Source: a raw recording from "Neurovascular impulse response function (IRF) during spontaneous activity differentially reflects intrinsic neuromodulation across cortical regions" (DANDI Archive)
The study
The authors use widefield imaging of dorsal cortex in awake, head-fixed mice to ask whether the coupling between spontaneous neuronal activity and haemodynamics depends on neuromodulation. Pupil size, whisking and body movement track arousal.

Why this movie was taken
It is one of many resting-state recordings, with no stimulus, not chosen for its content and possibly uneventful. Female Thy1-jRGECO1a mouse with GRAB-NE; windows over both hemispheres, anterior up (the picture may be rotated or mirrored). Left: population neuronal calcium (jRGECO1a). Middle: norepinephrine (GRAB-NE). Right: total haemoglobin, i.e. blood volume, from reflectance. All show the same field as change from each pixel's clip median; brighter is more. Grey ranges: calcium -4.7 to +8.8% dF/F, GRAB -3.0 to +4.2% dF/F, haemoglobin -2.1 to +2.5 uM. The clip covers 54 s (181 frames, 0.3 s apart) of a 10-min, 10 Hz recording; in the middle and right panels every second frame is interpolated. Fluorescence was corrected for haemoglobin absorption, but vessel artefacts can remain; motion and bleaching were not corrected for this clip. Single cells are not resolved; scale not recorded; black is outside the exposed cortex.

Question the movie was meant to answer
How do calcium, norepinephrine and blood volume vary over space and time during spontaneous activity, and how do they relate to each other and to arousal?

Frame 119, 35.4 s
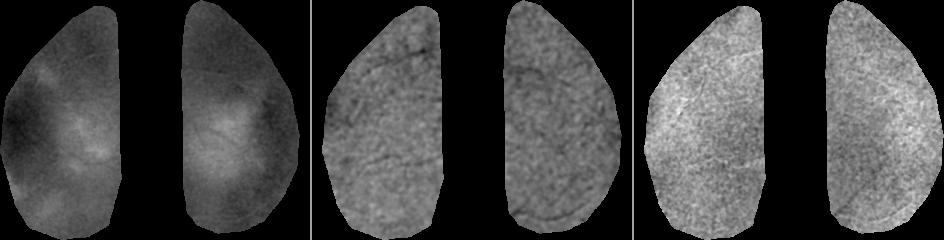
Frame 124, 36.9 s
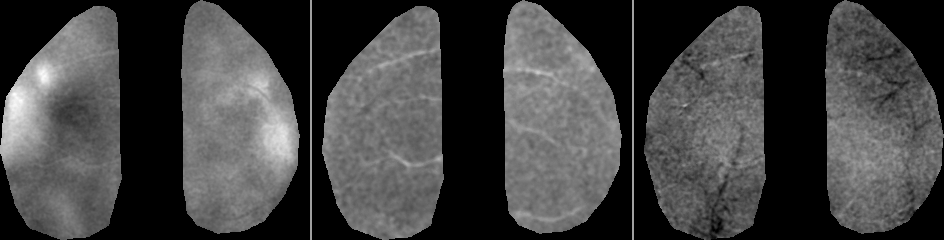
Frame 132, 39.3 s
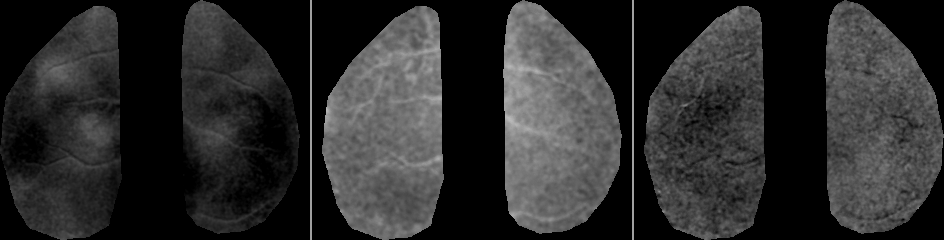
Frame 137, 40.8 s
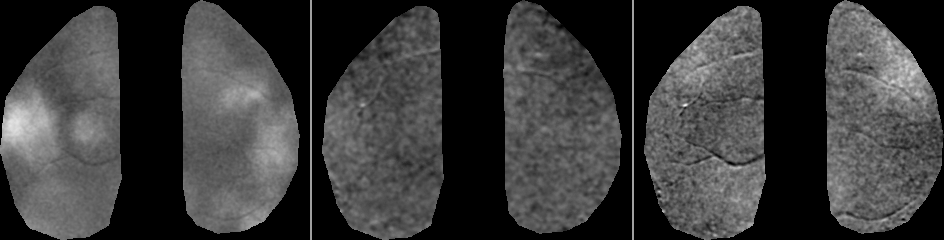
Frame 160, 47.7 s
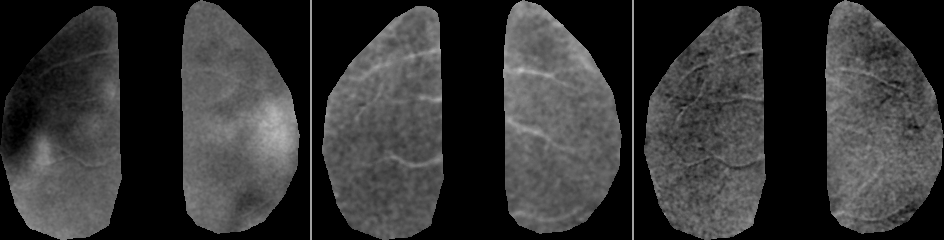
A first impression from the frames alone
The quiet medial core can fire alone inside a silent ring, reversing the usual arc pattern within about 0.6 s. Seen: in most medial episodes calcium is high in an arc and lower in the core (0-3, 9.0, 16.8-18.3, 29.7 s). At 39.3 s a compact patch at the core's position is the brightest part of an otherwise silent medial field. At 39.9 s that position is the darkest, and at 40.8 and 43.2 s it is bright again inside a darker ring. It is active with lateral cortex silent (39.3 s) and with lateral cortex firing (40.8, 43.2 s), so it is not simply slaved to the lateral field. Inference: the core is a separate functional module, perhaps one body-part representation with its own thalamic drive and mutual inhibition with its neighbours. A sign reversal argues against the core being merely a region of weak indicator expression or vessel shading. The notes mention reversal at 40.8 s but do not explain the fast flipping.

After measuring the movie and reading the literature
Small medial cortex patch fluctuates partly on its own
In one resting mouse, a small spot of sensorimotor cortex that usually rises and falls with its surroundings was for moments brighter or darker than they were, in both recordings examined, as expected if it is a separate body-part area, perhaps the hindlimb.

Tests that would identify the area (limb stimulation, atlas, limb video) could not be run, and several checks came out against the bolder reading. They come first. Fast flips are not more numerous than a same-spectrum surrogate gives (8 against a mean of 6.3). They do cluster in this clip (p=0.001, window chosen afterwards), but in only 1 of 4 recordings. In a second mouse the patch is no more variable than about three quarters of medial sites. The right-hemisphere partner fails in the same mouse's other recording.

What is seen is narrower and firm. In one mouse a compact left medial patch near (86,127) is at times brighter and at times darker than its ring: 15 and 9 of 181 frames beyond 1.5 SD. A template from nine frames in the flagged interval matches 24% of 162 frames outside it, more than at any of 477 sites. In this mouse's other recording a variable patch lies 3.6 px from where landmarks predict it (random P=0.02), and the template scores best about 8 px from the prediction. Vessel components explain 13%, and the norepinephrine sensor shows little of it here (r=0.08), although r is 0.26-0.37 in the second mouse.

The first description needs correcting. The core is not usually quiet: it climbs nearly as high as the ring in arc episodes and follows it (r=0.95; 0.80 after removing the field mean). At 39.3 s it is only less low than its neighbours; frames 137, 161 and 164 are better rises. The patch overlaps the arc's inner flank and is not its exact negative. In the other recording the core is among the brightest sites, which speaks against fixed poor labelling.

The simplest explanation is a somatotopic field, perhaps hindlimb, sharing broad activation with neighbours while fluctuating partly independently at rest. Blood volume follows the calcium contrast above chance in 4 of 4 recordings, but only marginally in this mouse. The limb identity and cause are inference. Positive core-ring correlation gives no support to mutual inhibition. Larger fluctuation at smaller pupil appears in 2 of 4 recordings.

Processing did not make the patch, since frames are not averaged and smoothing is far finer, but median subtraction removes any absolute silence and 3.3 Hz sampling can alias faster rhythms.

The nearest paper opened, in the same transgenic line, already delineates hindpaw and other fields from resting dynamics; spontaneous limb-like events are known from voltage imaging. What remains is one patch's dissociation in one mouse. The record does not describe it; the paper was not found.

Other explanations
(a) Passing waves or delta-band activity aliased by 3.3 Hz sampling, rather than a discrete field: about 20%. For: flip count at chance; other regions change as fast. Against: template best of 477 sites on held-out frames. Can coexist with the main explanation.
(b) Mutual inhibition or an autonomous module: about 5%. Against: core and ring stay positively correlated (0.80 after field-mean removal). For: clustered flips, 1 of 4 recordings. Not directly tested.
(c) Gain difference alone (weak labelling): about 5%. Could contribute at f132. Against: core lower than ring at f141-143, higher at f137/161/164; slope 0.98; core among the brightest in the other recording.
(d) Motion, vessel shading or haemoglobin-correction error: about 5%. Against: 13% explained by vessel components; non-vascular fixed shape; repeat. For: main-clip HbT coupling is marginal and calcium is itself corrected with haemoglobin.

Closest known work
NEAREST: PMC10592480 (opened at passages). Awake head-fixed Thy1-jRGECO1a mice, widefield: resting dynamics alone delineate whisker, forepaw, mouth, hindpaw and visual regions; hindpaw regions activate in locomotion. Same indicator and same kind of local region. Left as new here: only the frame-by-frame bright/dark dissociation of one medial patch from its ring in one mouse, not described in the passages read.
PMC7026117 (opened at passages): voltage-dye imaging; spontaneous hindlimb, forelimb and whisker template matches, also in quiet wakefulness. Differs in dye, speed and stimulus-defined templates.
PMC5174115 (opened at passages): review of spatially patterned slow-wave activity, with a hindlimb seed map.
PMC5328594 (opened at passages): spontaneous calcium maps for hindlimb and barrel S1 linked to spikes.
PMC3928052, PMC6632233 (alternating motifs; mirrored slow-wave activity): not in the open collection, known only from citations in a check, so leads.

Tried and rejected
First core ROI at (94,122) gave r=0.976 and was re-centred on the patch after PCA. The first HbT panel offset was wrong by 5 px; redone with zero mask mismatch, and only that is used. Spatial ICA maps were mis-scaled; automatic arc-hole centroids locked on the window edge; both dropped. Core-seeded residual maps always show a disc at the seed, so they are not counted as evidence; the held-out template test replaces them.
Projection, averaging and excerpting: calcium frames are single every-third frames, not averages or interpolated, and 0.8-1.5 px smoothing cannot make a patch some 25 px wide. Clip-median subtraction fixes zero, so 'silent' and 'firing' have no absolute meaning. Display saturation understates large episodes. Sampling at 3.3 Hz can alias, so the 0.6 s flip rate may come from faster rhythms. The 54-s excerpt makes any state trend weak.

